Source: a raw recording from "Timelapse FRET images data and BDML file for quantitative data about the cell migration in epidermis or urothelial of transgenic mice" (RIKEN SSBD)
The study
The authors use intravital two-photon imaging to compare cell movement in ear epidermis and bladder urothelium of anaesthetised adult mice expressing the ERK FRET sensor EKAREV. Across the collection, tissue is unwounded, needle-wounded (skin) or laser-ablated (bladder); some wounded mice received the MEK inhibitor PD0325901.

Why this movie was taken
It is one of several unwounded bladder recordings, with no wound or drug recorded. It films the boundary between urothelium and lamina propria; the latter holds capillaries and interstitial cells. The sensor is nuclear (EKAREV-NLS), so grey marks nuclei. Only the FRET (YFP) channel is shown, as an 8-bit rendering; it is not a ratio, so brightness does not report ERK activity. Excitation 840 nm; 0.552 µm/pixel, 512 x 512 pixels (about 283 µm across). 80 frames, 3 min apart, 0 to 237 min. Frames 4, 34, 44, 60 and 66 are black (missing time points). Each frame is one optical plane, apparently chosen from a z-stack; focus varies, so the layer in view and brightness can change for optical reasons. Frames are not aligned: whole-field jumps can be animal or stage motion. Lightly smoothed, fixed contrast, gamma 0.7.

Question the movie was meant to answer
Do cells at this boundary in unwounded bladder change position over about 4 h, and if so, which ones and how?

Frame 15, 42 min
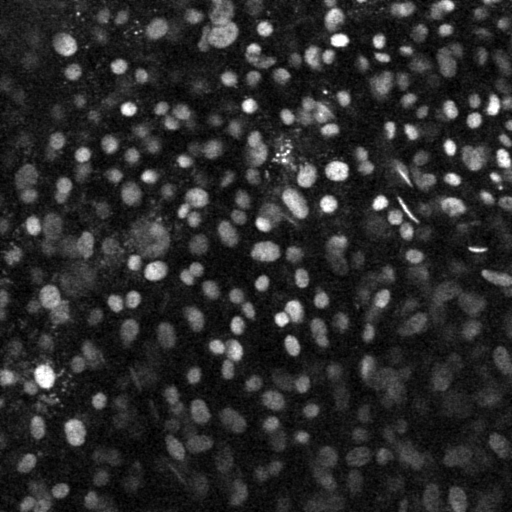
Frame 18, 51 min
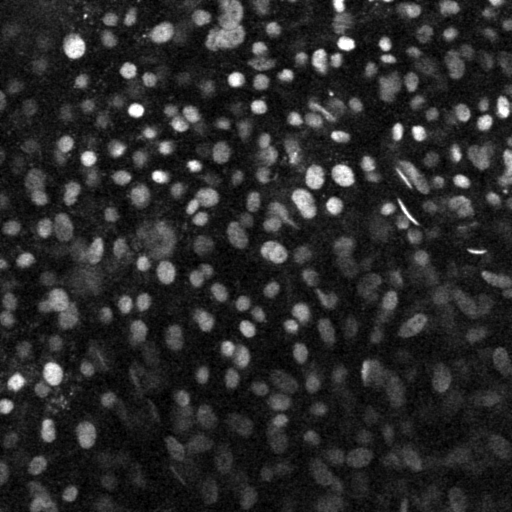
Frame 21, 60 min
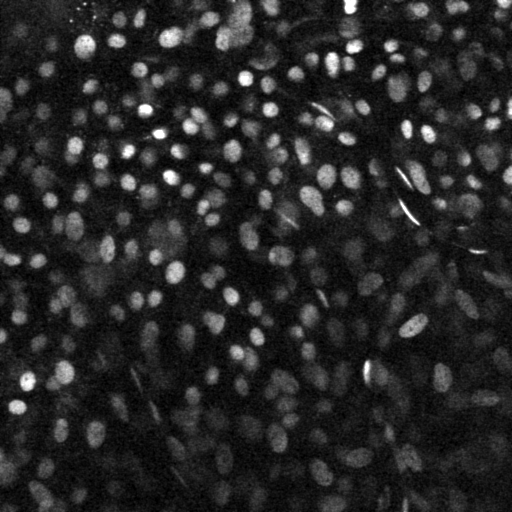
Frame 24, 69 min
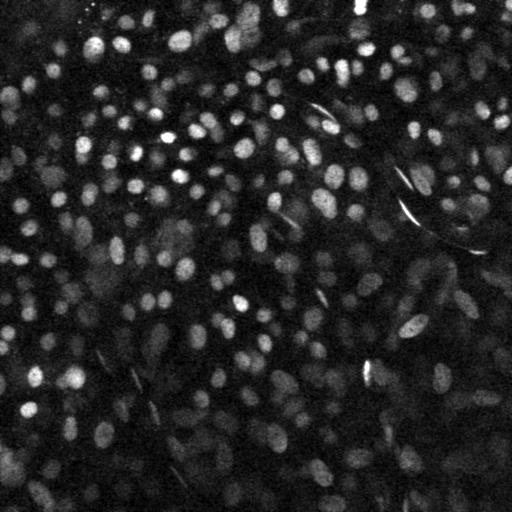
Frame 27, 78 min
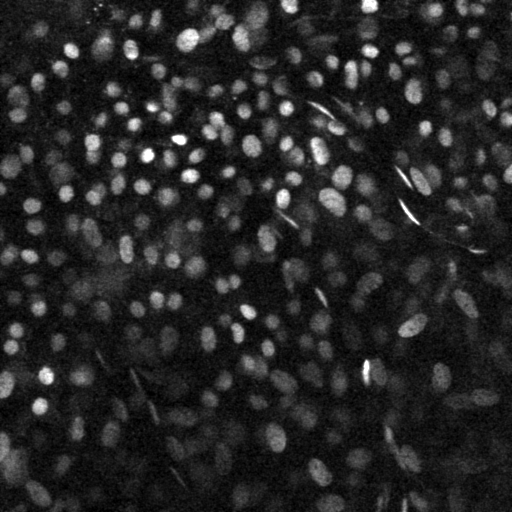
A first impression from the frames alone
The stroma in view barely strains, which disfavours local wall stretch as the cause of the slip. Frames: by eye on the contact sheets, two sharp fixed slivers roughly 95 µm apart keep their separation to about 1–2 µm from about 87 min to the end, while the sheet passes them by many tens of µm. Inference: in-plane stromal strain is only a few percent at most, so filling or relaxation of this patch cannot by itself produce the displacement. The force must come from the epithelium (crawling) or from outside the field (a pulled, unfolding or loosened sheet over a wall held still). The earlier notes kept slow wall stretch open without testing it this way.

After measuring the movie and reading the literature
Bladder lining slides over an almost undeformed bed
In one movie of a living mouse bladder the cell lining slid about 30 µm per hour over tissue that deformed by at most a few percent, so stretching of that patch cannot explain the slide, but the movie cannot say whether the cells crawl or are pulled.

What pushes or pulls the lining was not tested, and cannot be from this movie: there is no volume record, wider field or perturbation. What can be tested is whether the bed beneath it stretches. I tracked slivers and oval nuclei of the lamina propria, then followed epithelial nuclei in their frame.

The bed deforms little. Between about 90 and 237 min, 13 of 16 landmarks move under 2 µm, and 73 of 84 pairs more than 80 µm apart change by 2% or less. Strain from all 16 is within about 3% in every component at 95% confidence; the 11 in the lower field are tighter. An imposed 2% stretch was recovered as 1.9%. The reader's pair is probably the one 97 µm apart, which lengthens by 3%.

Some measurements go the other way. Three landmarks at the top shift 3-5 µm, some short pairs change by 13-21%, and the upper field, where the sheet still slides late in the movie, allows up to 8% contraction along x and 11% in area. By eye these slivers stay in place to a few µm while their focus changes. Before frame 18 few landmarks are in focus.

Over that bed the sheet moves at 25-40 µm/h for four hours; 424 of 517 tracks exceed 18 µm/h and one nucleus travels 88 µm, while stromal nuclei in the same frames stay still. Local deformation would need about 25-30% strain (inference), so it is rejected as the cause here. Choosing one plane from a stack can move a tilted sliver by a few µm, but cannot carry a nucleus past its fixed neighbours.

The conclusion that the force comes from crawling or from outside the field follows, but does not separate the two. The laboratory's earlier protocol clamps the bladder wall to a suction window while the organ is distended. If used here, a rigid patch is expected and says little about the rest of the wall, so the finding's own refuter partly applies. Active gliding is modestly favoured from reviews reporting gliding over interstitial tissue and slowing by dasatinib.

The fast slide is in 0 of 3 other unwounded movies. In one, nuclei move under 1 µm/h relative to a fixed sliver; in another 2-4.5 µm/h with unreliable landmarks; the third could not be measured. The claim therefore covers this one movie.

The likely source paper could not be opened, but its title and the reviews say gliding is its main result. What remains is a useful control on a known phenomenon.

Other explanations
1. Local stretch or relaxation of the wall in view. Against: counts and strain above, with a 2% control recovered. For: a few upper landmarks shift 3-5 µm and the upper-field interval reaches -8% in x. Too small by several-fold; about 5%.

2. Passive traction from outside the field (filling or creep of the unclamped bladder, unfolding, a loosened sheet). For: the lab's earlier protocol holds the anterior to cephalad wall on a vacuum window at about 20 kPa with 15-20 cm H2O inside. If used here, a patch rigid only because of mounting is expected, which is the finding's own refuter. Motion is one-way and uniform, and absent or slow in the other movies. Against: steady speed and no evident stretching of the sheet along its path, which is weak. About 40%.

3. Active crawling. For: lab reports. Against: no direct evidence here; about three times the 10 µm/h quoted for wounded urothelium; 0.7-0.9 µm/h in other3. About 55%.

4. Stage or animal drift: excluded, since moving and fixed nuclei share frames.

5. Focus or plane choice: each frame is one plane from a stack and the plane deepens. This can shift a tilted sliver by a few µm and select which cells are seen, but cannot carry a nucleus 88 µm while its neighbours stay. Under 3% for the slide.

6. Tracker error: forward-backward checks were used; mistracked landmarks in a check were dropped.

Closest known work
Nearest opened: PMC7383902, a review from this field citing the 2018 paper; states that urothelium, not epidermis, glides over interstitial tissue. Same phenomenon. Left as new: only the numerical bound on stromal strain in one movie, and even that may be in the unread paper.

PMC6387119 (opened): summarises the 2018 paper; 10 µm/h after ablation, dasatinib slows it. Differs: wounded speeds, no stromal reference in the passage read.

PMC5112504 (opened): same sensor and lab; vacuum window and saline reservoir. Differs: pressure experiments, no sliding in the passages read. That the same mounting was used here is inferred.

Sano 2018: no PMC id, not opened.

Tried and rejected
First landmark set (threshold 0.6): F, K, N, P and T jumped to passing epithelial nuclei; replaced. The affine script failed with a KeyError, replaced by checks. The earlier figure of 'about 1%' came from one 11-landmark set; the bootstrap over 16 widened it to about 3%, and the upper field is looser. Automatic sliver tracks in the other movies jumped; the two look-alike slivers in other4 also gave inconsistent shifts. The first velocity-map script failed on syntax (rerun in 31). The small sheet convergence is not claimed as a sink, since focal depth selects cells. Eight searches did not find the source in PMC.

